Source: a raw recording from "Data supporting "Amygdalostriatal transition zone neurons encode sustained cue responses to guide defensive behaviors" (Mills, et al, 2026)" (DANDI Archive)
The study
The authors image calcium in Drd1a- or Drd2-expressing neurons of the amygdalostriatal transition zone (ASt), between the amygdala and the tail of the striatum, in freely moving mice during a reward/shock tone task or contextual fear conditioning. They ask how these neurons represent threat and reward cues and how this relates to defensive behaviour.

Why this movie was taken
It is one of many recordings, from the contextual fear conditioning set: male Drd2-Cre mouse J917, day 4, in the conditioned context; the same mouse was also filmed in a control context. One-photon head-mounted Miniscope; the calcium indicator (not named) brightens when a neuron is active. Left: fluorescence, mostly out-of-focus glow. Right: local change from each pixel's baseline (30th percentile of this clip), smoothed, with diffuse background subtracted, -1.4 (black) to +12.1 raw units (white); active cells are bright spots, paired light and dark edges are residual motion. The clip runs 0 to 59.57 s (178 frames, about 0.34 s apart, each averaging 5 raw frames), starting 176 s into the recording. No stimuli are logged and behaviour is not shown. Motion-corrected by the authors; bleaching uncorrected; scale not recorded. The excerpt was not chosen for its content and may be uneventful.

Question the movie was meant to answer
Do Drd2-expressing ASt neurons show calcium activity while the mouse is in the conditioned context, and if so where, when and for how long?

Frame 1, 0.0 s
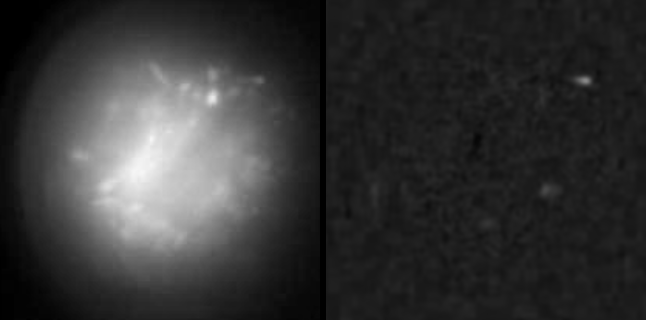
The Drd2-expressing neurons of the ASt are probably mostly striatal-type GABAergic spiny projection neurons, the indirect-pathway-like class. In striatum generally, such cells rest at hyperpolarised potentials and fire sparsely, needing convergent excitatory input to spike; D2 receptors, coupled to Gi, tend to lower their excitability. In ASt that input is thought to include cortical, thalamic and amygdala afferents. When a cell spikes, calcium enters through voltage-gated channels and the indicator brightens, then fades over a second or so as calcium is pumped out and unbinds. Here the mouse is back in the context where it was shocked, so any drive would come from context, memory or its own behaviour, not from a logged cue.

At the start the population is mostly quiet, with few cells above baseline. The clearest signal sits at the end of a thin, process-like structure at the margin of the labelled field, so it may be a small soma or a neurite. A rounder, weaker source deeper in the field fits a soma, probably slightly out of focus, and a third is barely detectable. The brightest compact cell in the raw fluorescence shows no change, so its brightness reflects resting indicator level, not present activity. One frame cannot tell whether these signals are rising or decaying.

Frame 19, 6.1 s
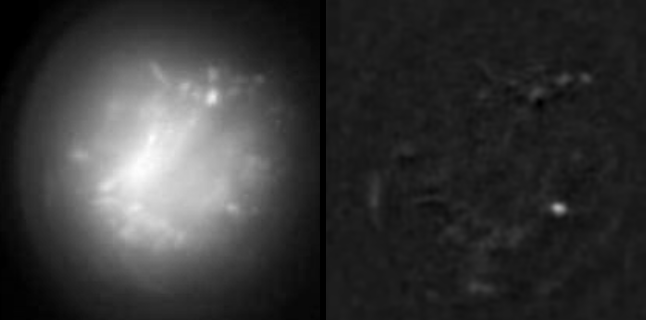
Single Drd2-expressing neurons are now firing in turn rather than as a group. The source that was barely detectable at 0 s became the brightest in the field by 1 s, fitting a compact soma in a burst of spikes. It had dimmed by 2 s but brightened again near 4 s, so it probably received a second burst while calcium was still being cleared. A cell touching it also fired twice, near 2.4 and 4.6 s, each time about a second after the first, and became the brighter of the two at 5 s. That different time course argues for a separate neuron rather than scattered light. By 6.1 s both are near baseline, and another soma on the other side of the field has switched on within the last second.

The weak, deeper source seen at 0 s lost half its signal in about 3 s and kept fading, so it was probably already decaying. The outer marginal source declined just as smoothly, to about a third by 6.1 s, so its burst had probably ended before the clip. Around 5 s a second marginal source, further inward, switched on beside it, so the beaded row there includes at least two sites active at different times. Faint streaks and light-dark edges near it are probably motion. With no logged cue or behaviour, what drives these bursts remains unknown.

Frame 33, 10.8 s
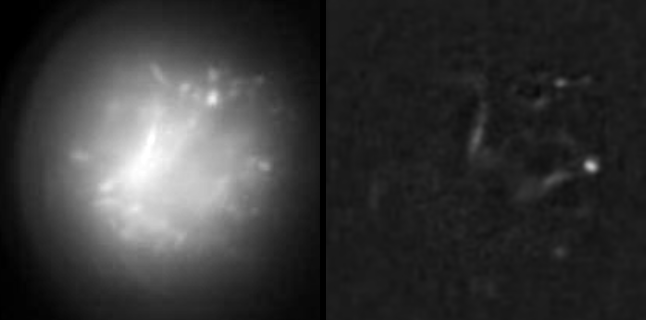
One Drd2-expressing neuron finished its burst and, after a near-silent gap, another took over, so firing remains sparse and sequential. The soma that had just switched on at 6.1 s peaked near 6.7 s, lost about half its signal by 7.7 s and was almost at baseline by 9.1 s. This smooth decline without a second rise fits one short burst followed by calcium clearance and unbinding from the indicator. Between 10.1 and 10.8 s a different soma brightened sharply, the fast onset expected when spikes open voltage-gated calcium channels.

An elongated structure pointing toward that soma brightened at the same time. It may be its dendrite, carrying calcium from back-propagating spikes, but its broad, diffuse far end also fits out-of-focus neuropil or tissue shift. A second elongated structure, deeper in the field, was visible by 7.7 s, weakened by 9.1 s and strengthened again by 10.8 s. It is probably a neurite bundle or moving tissue edge, and cannot be assigned to a cell.

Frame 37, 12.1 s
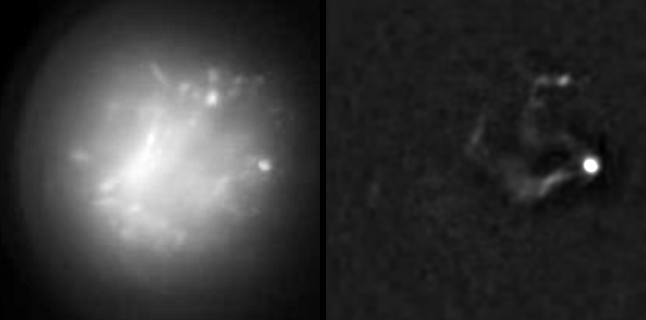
The Drd2-expressing neuron that switched on just before 10.8 s is still gaining calcium. Its soma brightens at every step to 12.1 s and now stands out even in the raw fluorescence. A rise lasting more than a second probably reflects a sustained spike train, with calcium entry outpacing clearance, plus some indicator lag. Its centre reaches the top of the change display, but the raw fluorescence is still climbing, so the cell has not yet peaked.

The elongated structure pointing toward it strengthened until about 11.4 s, then nearly levelled off while the soma kept rising. This weakens, but does not exclude, the dendrite reading. Its diffuse end spread and faint curved bands appeared nearby, which fits out-of-focus neuropil; the tissue is displaced too little at this time for motion to be the main cause.

The marginal process also strengthened after 11.4 s, and an adjoining segment appeared by 11.8 s. This may be renewed activity overlapping the soma's burst. Meanwhile the deeper elongated structure faded, and a weak isolated source elsewhere disappeared, so there is no population-wide activation.

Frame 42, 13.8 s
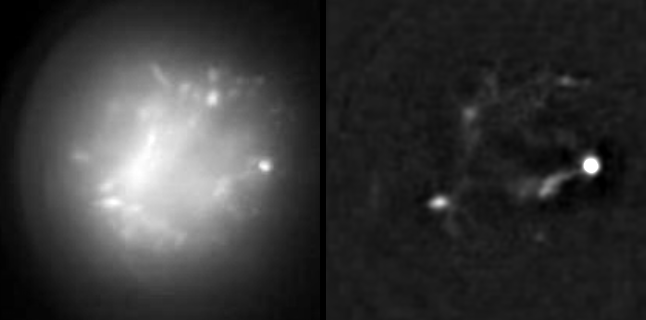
The Drd2-expressing population now has two strongly active neurons at once, so the earlier one-after-another pattern was not strict. The first soma stays at the display ceiling and its raw fluorescence is still rising at 13.8 s, about 3 s after onset, which probably means spiking continued rather than a single brief burst decaying. Across the field, a second soma, barely visible at 13.1 s, rises steeply by 13.8 s and brightens in the raw fluorescence too, fitting the onset of a new burst.

The structure pointing toward the first soma sharpens, but its gain is strongest partway along, at the place where the weak deeper source sat at 0 s, where signal doubles after 13.1 s. This favours a separate soma starting to fire there, on top of whatever neurite or out-of-focus neuropil makes the band. A small separate source appeared at 12.5 s, peaked around 13 s and was almost gone by 13.8 s, probably a weak event. The marginal process weakened. A faint rounded spot and streaks that emerged deeper in the field after 13.1 s could be another cell, neurites or tissue motion.

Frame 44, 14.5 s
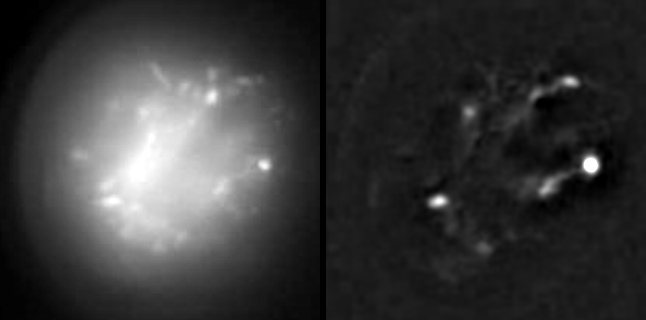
More sites of activity join the two firing Drd2-expressing neurons, so the overlap is widening while still involving only a few cells. At the margin, a source that was weak at 13.8 s brightens sharply at both later time points. It lies between the two marginal sites active earlier, too far from either for tissue shift to explain, so it is probably a third marginal cell or another part of the same process. A segment running inward from it lights up too. The compact end also brightens in the raw fluorescence, which supports real activity, but the dark edge beside the inner segment and a shared shift of under a pixel mean motion probably exaggerates that segment.

The first soma remains at the display ceiling, and in the raw fluorescence it crests around 14.1 s. The compact source along its presumed neurite keeps rising until 14.5 s, after the soma has crested, which supports a separate soma there. The second soma rises slightly by 14.1 s, then roughly levels off, so calcium entry and clearance may be near balance. The deeper spot noted at 13.8 s brightens further and persists as a rounded source, making a soma more likely. Another faint source emerges near the opposite margin by 14.5 s; its identity is uncertain.

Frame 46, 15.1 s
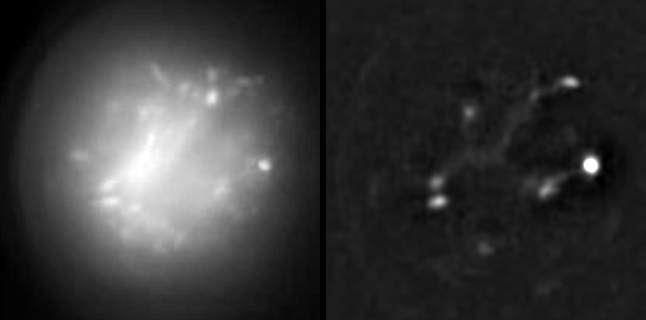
A new Drd2-expressing neuron has probably begun firing right beside the second active soma. Its site shows no signal above baseline at 14.8 s but a distinct compact spot by 15.1 s, matching a source that brightens slightly in the raw fluorescence. Onset within one time step fits spike-driven calcium entry. Because the second soma dims while this neighbour rises, scattered light from that cell is unlikely to explain it. The second soma's decline suggests its firing has slowed enough for clearance to outpace calcium entry.

The first soma still fills the display range over 4 s after onset, but its raw fluorescence has fallen about 15% from the crest near 14 s, so clearance now exceeds entry there too. The compact source beside it dims modestly. At the margin, the inner segment fades together with its adjoining dark edge, but the compact end persists. This supports motion as a large part of that segment's earlier brightening, with real activity at the end. A faint band now running from there toward the new cell is too diffuse to call a neurite, and tissue shift may also inflate the new cell's apparent rise.

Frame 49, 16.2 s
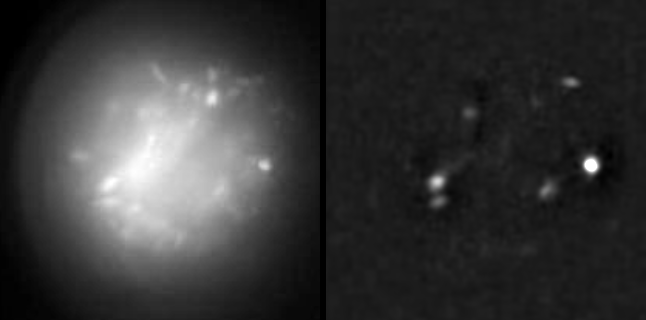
The Drd2-expressing neuron that switched on beside the second soma has had a real burst and is already past its peak. It rose steeply by 15.5 s, crested around 15.8 s and dimmed slightly by 16.2 s, also standing out in the raw fluorescence. It stayed bright as the diffuse band faded, so tissue shift is unlikely to explain its rise. A short streak leading from it strengthened and weakened along with it, perhaps a proximal dendrite, though it overlaps the band.

Its neighbour dimmed at every step, consistent with clearance after firing slowed. The marginal source, the deeper spot and a faint source near the opposite margin also declined, so activity is narrowing to fewer cells. The first soma still reaches the display ceiling over 5 s after onset, but its raw fluorescence is down about a quarter from its crest, a slow clearance compared with its neighbours. The link to its presumed neurite has nearly vanished, leaving a compact, slowly dimming body at the place of the weak source seen at 0 s, so this is probably a separate soma that has fired again.

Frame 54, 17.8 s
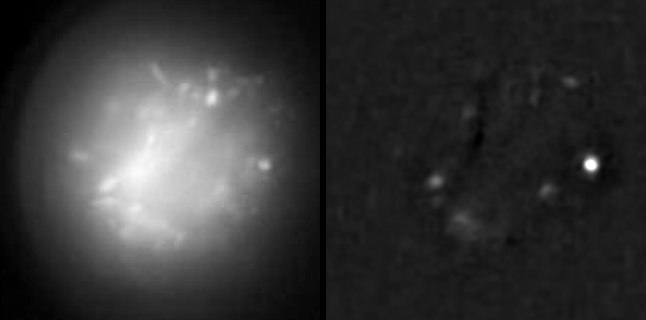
The Drd2-expressing cells are mostly in a recovery phase, with calcium being cleared and no new compact soma switching on. The neuron that crested near 15.8 s dims smoothly to less than half its 16.2 s signal, while its neighbour nearly reaches baseline. Neither rises again, so both have probably stopped firing or slowed sharply. The deeper spot, the marginal source and the compact body near the first soma also fade, the last of these more slowly.

The first soma still has a core at the display ceiling about 7 s after onset, but its raw fluorescence has fallen smoothly to about half its 14 s crest. It is recovering like the others, only more slowly, with no sign of a fresh burst.

From 17.2 s a broad, soft-edged patch grows near the decaying pair. It could be out-of-focus somata or neuropil becoming active, but a dark streak deepens elsewhere and faint streaks strengthen over the same period, so tissue shift is at least as likely.

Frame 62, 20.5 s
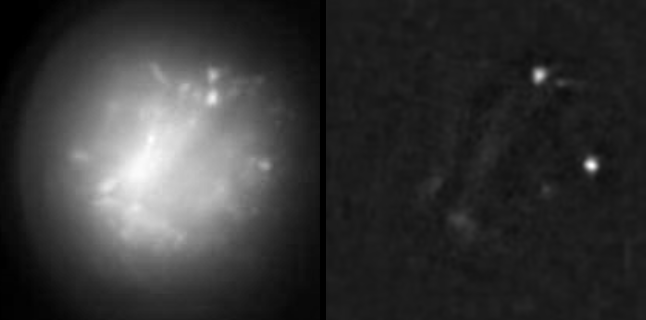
A previously quiet Drd2-expressing neuron fires a burst, taking over as the earlier cells recover. Its soma, next to the resting-bright cell that has shown no clear activity of its own, emerges at 18.2 s, reaches the display ceiling by 18.8 s and then dims steadily through 20.5 s, as expected when spiking slows and clearance takes over. A dark edge over the neighbour at 18.8 s shows that motion sharpened the onset. That edge is gone by about 20 s while the soma stays bright, also in the raw fluorescence, so the activity is real. Thin streaks beside it could be neurites or residual motion.

The first soma has cleared to about a third of its crest, along a smooth decay that needs no continued spiking. A small source beside the broad patch peaks at 18.8 s and is nearly gone by 20.2 s. It sits exactly where the second of the two touching cells fired between 2 and 5 s and brightens in the raw fluorescence, so it is very probably that neuron firing again. The broad patch fades more slowly alongside the dark streak, so tissue shift stays possible for the patch alone. The other earlier sources decay further.

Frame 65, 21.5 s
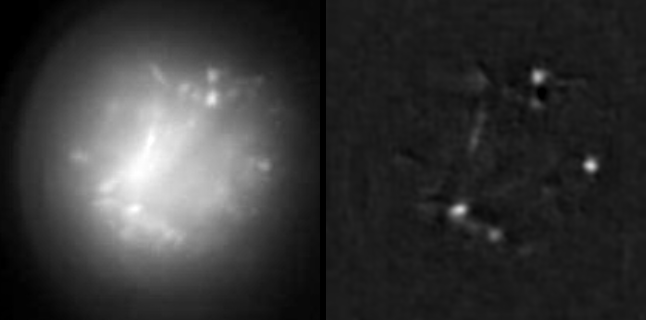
A Drd2-expressing neuron adjoining the broad patch begins a new burst while the two brightest cells keep clearing calcium. A weak signal there grows only modestly by 21.2 s, then sharpens by 21.5 s into a bright, compact source that also stands out in the raw fluorescence, as expected from rapid spike-driven calcium entry. A smaller source nearby rises with it, joined by a faint bridge. This is the same site that fired at 2 to 5 s and again at 18.8 s, each time without the brighter cell, so the two are probably separate neurons, perhaps sharing input now, rather than a soma and its neurite.

Tissue shift at 21.5 s makes the size of this onset uncertain. The resting-bright cell gains a dark edge on one side and a light edge on the other, so this is displacement rather than inhibition, and the thin streaks appearing elsewhere probably share that cause. The first soma and the neuron that fired at 18.2 s both dim only slowly, fitting gradual clearance with perhaps some residual spiking.

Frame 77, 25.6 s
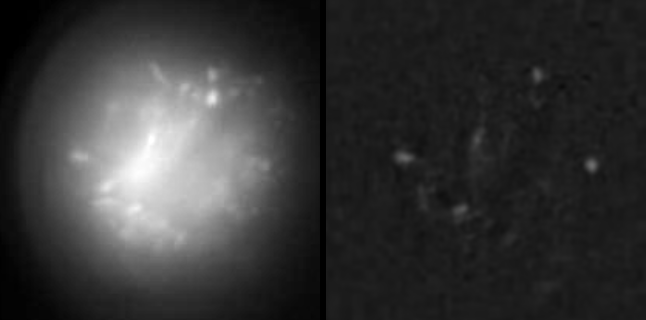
Neighbouring Drd2-expressing neurons fired in quick succession, then cleared their calcium. The brighter cell of the 21.5 s pair reached the display ceiling by 22.2 s, then dimmed stepwise to a weak signal by 25.6 s. Its smaller companion did not follow that rise. Instead, a third compact source switched on between the two by 22.9 s, bright in the raw fluorescence as well, and was almost gone by 24.9 s. It occupies the site of the soma that fired at 1 and 3.7 s, so that neuron has very probably fired again. These separate time courses favour distinct somata, possibly sharing input, over one soma and its neurite. The smooth decays fit short bursts, unlike the first soma, which is still fading about 15 s after onset.

The deeper elongated structure brightened until about 23 s, when displacement was near its largest, and faded by 25.6 s. It outlasted most of the dark motion edges, so some neurite calcium is possible, but tissue shift remains a strong alternative. A small source at the margin, with a short tail, appeared by 24.9 s as those edges subsided and persisted at 25.6 s, so it probably reflects a new, modest burst.

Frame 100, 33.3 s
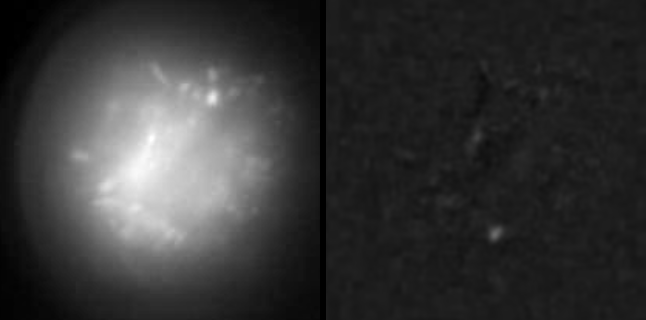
The Drd2-expressing population is returning to near rest: earlier bursts clear and only isolated neurons replace them. The first soma and the neuron that fired at 18.2 s fade into background by 33.3 s, roughly 22 and 15 s after onset. The modest marginal burst is also gone by about 32 s. All three fade along smooth decays with a time constant near 6 s, whereas the soma that fired at 23 s cleared with one near 1 s. The marginal burst was weak, so calcium load alone does not set the pace; slow clearance or strong indicator buffering in particular cells fits better, though a gradually waning spike train cannot be excluded.

One soma-sized source on the inner side of a fading cell appears by 26.9 s, strengthens again near 29 s and is gone by 33.3 s, probably two modest bursts. The small site that fired at 18.8 and 21.5 s fires near 27.6 s, falls silent, then returns at similar strength at 33.3 s. Two faint spots around 31.6 s do not persist: one is the soma that fired at 6.1 s, weakly active again, the other a marginal source.

The deeper elongated structure brightens and dims twice before 32 s without a steady trend. Dark edges beside it keep tissue shift a strong explanation.

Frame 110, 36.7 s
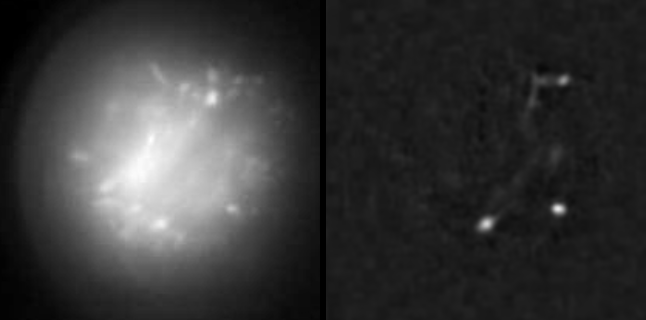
After a short near-rest, several Drd2-expressing neurons fire again, so the quiet at 33.3 s was a pause rather than the end of activity. The burst visible then cleared within about a second. By 35.0 s two other compact sources appear, both at sites that fired earlier. One, the weak source of 13 s, fades by 36.0 s, again a brief event. The other, the soma that fired at 6.1 s, rises steeply by 35.7 s, nears the display ceiling by 36.0 s and stays close to it at 36.7 s, also brightening in the raw fluorescence, as expected from continued spiking.

Between 36.0 and 36.7 s another soma switches on strongly beside the site that was active at 33.3 s. It lies exactly where the neuron of 1, 3.7 and 23 s fired, so this is very probably that cell again, and not its neighbour refiring. A compact marginal source brightens at the same time, so these distant cells may share input. The faint band leading from the soma could be its dendrite, but the band and the streaks near the margin also fit neuropil or tissue shift.

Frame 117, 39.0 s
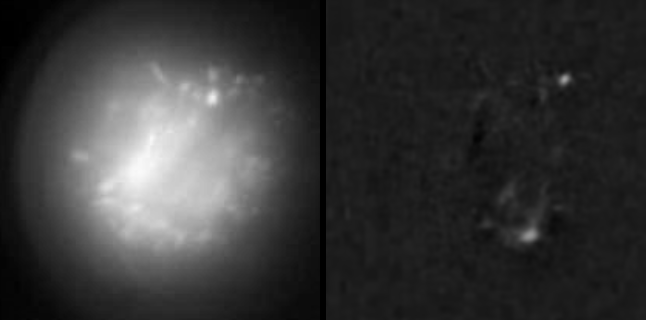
The Drd2-expressing neurons end one overlapping set of bursts as a new site starts up between two of them. The soma that switched on by 36.7 s peaks at 37.0 to 37.4 s, then falls steeply and is almost gone by 39.0 s, while its neighbour declines throughout. This cell cleared equally fast after its earlier bursts, with a time constant near 1 s, against about 6 s for the slowest cells. How fast calcium falls therefore seems to be a property of each neuron more than of each burst.

The marginal source peaks slightly later, around 37.4 to 37.7 s, and stays active. Its inner segment and a thin, bending continuation strengthen, then nearly vanish by 38.4 s. A neurite could clear calcium faster than its soma because of its high surface-to-volume ratio, but a dark edge beside it keeps motion possible.

From 38.4 s a diffuse patch condenses into a brighter, soma-like source with two branch-like streaks. Its raw fluorescence rises as much as the change signal does, and the tissue is displaced very little, so this is probably a neuron loading its soma, and perhaps its dendrites, with calcium.

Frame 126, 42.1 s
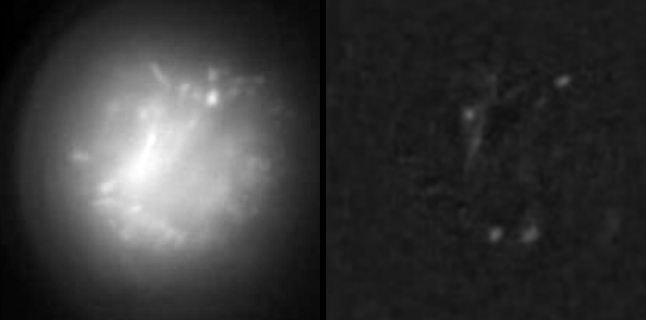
Two separated Drd2-expressing neurons begin firing together while the previously active pair clears calcium. One soma-sized source appears next to the fading soma noted at 39.0 s, at the small site that has already fired repeatedly, most recently at 33.3 s. The other, beside the deeper elongated structure, is at the deeper spot active around 14 s. Both are barely visible at 41.7 s and distinct by 42.1 s. Near-simultaneous onset could reflect shared input, but a single coincidence is weak evidence, and both have fired apart before.

The soma that condensed by 39.0 s stays compact and dims gradually for 3 s, supporting real activity that is now waning. Its branch-like streaks fade much sooner, mostly by 40.0 s, as dendrites clearing faster than the soma would, though out-of-focus neuropil is possible. The marginal source declines to about 40 s, rises modestly again near 41 s, then falls, so it probably received a second, smaller burst.

The deeper elongated structure switches from a dark streak to a light one between 40.4 and 41.1 s at nearly the same place, which favours motion or focus change over neurite calcium. The rounded source beside it is less easily explained that way, though motion may alter its apparent strength.

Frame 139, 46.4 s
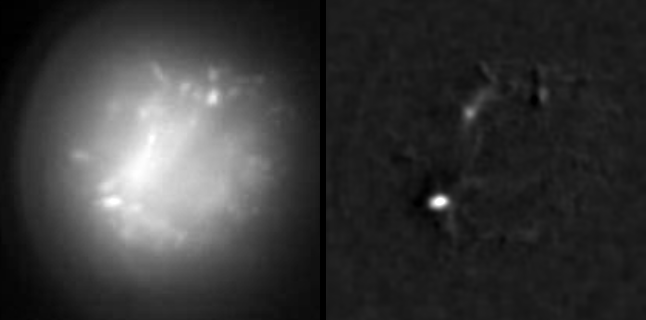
A Drd2-expressing neuron fires a strong new burst after the population had nearly fallen silent. Its site is the second soma of 13.8 s, so this neuron has very probably fired again after about 30 s of quiet. It is at baseline at 45.1 s, weakly active at 45.8 s and at the display ceiling by 46.4 s, when the soma also stands out in the raw fluorescence. So steep a rise fits an accelerating spike train. Tissue shift, seen as a dark-light pair at the resting-bright cell, may add to its dark rim but is unlikely to explain the soma's brightening.

Of the two cells that appeared together at 42.1 s, one is almost gone by 43.4 s, while the other fades more slowly until 44.4 s. The first also cleared quickly after its earlier bursts and the second slowly, so this difference says little about shared input. The second then brightens again to a higher level by 45.8 s, alone. That rise, while the elongated structure beside it fades, supports a separate soma firing again. A band extending from it toward the margin brightens too, perhaps a dendrite or out-of-focus neuropil. The marginal source and the older soma near the vanished cell clear to near baseline without refiring.

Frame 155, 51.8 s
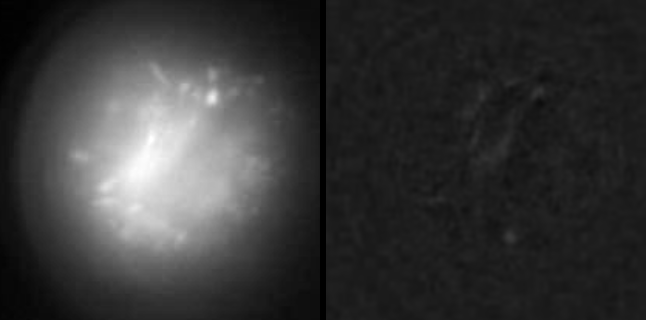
The Drd2-expressing population is falling back to near rest as its last strong burst ends and calcium is cleared. The neuron that reached the display ceiling at 46.4 s still has a saturated core at 47.5 s, then dims at every later step and is essentially gone by 51.8 s. This smooth decline over about 4 s, with no second rise, fits spiking that stopped or slowed sharply around 47 to 48 s. Its time constant, near 2 s, is close to that of its burst at 14 s, while the first soma faded along a smooth decay near 6 s. Each cell's own calcium clearance or indicator buffering therefore explains the first soma's long tail at least as well as continued spiking does.

The refiring soma beside the deeper elongated structure also fades, losing its compact form by about 50 s. The bands around it then lengthen and change position as the dark-light pair at the resting-bright cell subsides, so tissue relaxing after a sustained shift explains them better than dendritic calcium. A faint, rounded source appears elsewhere by 51.8 s, possibly a weak new burst, but still too dim to be sure.

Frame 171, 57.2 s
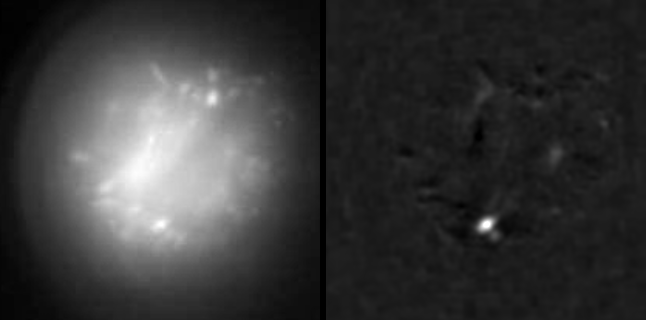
The Drd2-expressing neurons leave near rest through another run of staggered bursts, all in cells that have fired before. A compact soma, weak at 52.8 s, peaks around 53.5 s and clears almost completely by 56.2 s, fitting a short burst; it is the site of the 6.1 and 36 s bursts. A softer, elongated source, also active near 27 to 30 s, starts slightly earlier, by 52.5 s, and holds nearly steady until 56.2 s before dimming, probably an out-of-focus cell spiking for longer. The faint source at 51.8 s was only a weak event, gone by 52.8 s.

The small site that fired at 33.3 and 42.1 s is bright by 54.5 s, dips, then rises again at 56.2 s, probably from renewed spiking. By 57.2 s it is weak, while the adjacent soma of 1, 23 and 37 s reaches the display ceiling and brightens strongly in the raw fluorescence. Their offset supports neighbours firing in succession. Widespread dark edges show tissue shift at 57.2 s, but this cannot easily explain so bright a soma. The marginal process brightens briefly around 54.5 s, when motion edges also appear nearby, so activity there is uncertain.

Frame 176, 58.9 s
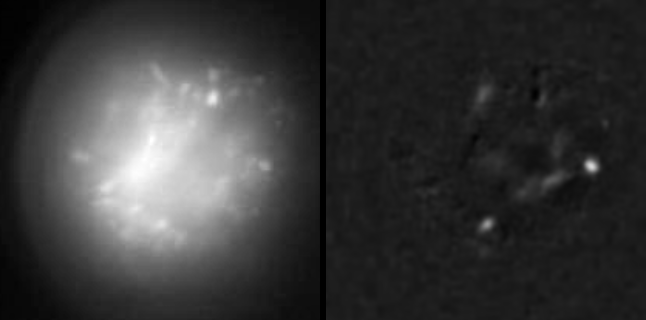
Activity passes to another Drd2-expressing neuron as the cell that fired at 57.2 s clears its calcium. That earlier soma holds near the display ceiling until about 57.9 s, then dims at each step to a modest signal by 58.9 s, fitting a burst that stopped or slowed sharply. Its weaker neighbour is gone by about 58.2 s. The next soma, near the opposite margin, is barely detectable at 58.2 s, clear at 58.6 s and bright by 58.9 s, also in the raw fluorescence, as expected when spikes bring calcium in faster than it is cleared. It sits at the site of the first soma, so that neuron has very probably begun a second burst after about 25 s at rest.

A band pointing toward it strengthens with it, at the same place as at 10.8 s. Between the two bursts this band stayed at baseline, even through the largest tissue shifts, so it reports something active together with this soma: its dendrite, or out-of-focus neuropil sharing its input. A gap separates it from the soma and its far end is diffuse, so the two cannot be told apart. Near the clip's end, firing is still sparse and staggered; what drives it in this context cannot be determined here.

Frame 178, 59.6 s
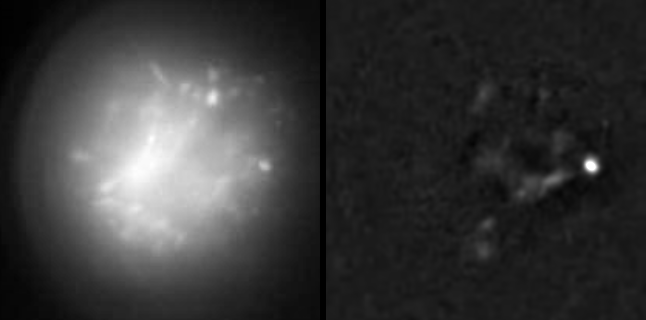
The first soma, firing again, is still loading calcium as the clip ends, so its spikes are probably still bringing calcium in faster than it is cleared. It reaches the display ceiling by 59.2 s, and the saturated core widens by 59.6 s. The neuron that fired at 57.2 s keeps fading to a faint remnant, while a soft, weak source emerges beside it, where a faint one also appeared at 14.5 s; it is probably a neighbour starting to fire.

The band pointing toward the bright soma gains signal at its far end by 59.2 s, then nearly levels off while the soma keeps rising, as it did after 11.4 s. Its repeated pairing with this cell argues against tissue shift, but the gap and diffuse end still leave a dendrite and out-of-focus neuropil both possible.

Over the minute, these neurons were active in the conditioned context as scattered, sometimes overlapping bursts, mostly in a small set of cells that fired repeatedly, with signals lasting from about a second to roughly 20 s. Without behaviour, this cannot be tied to threat memory.

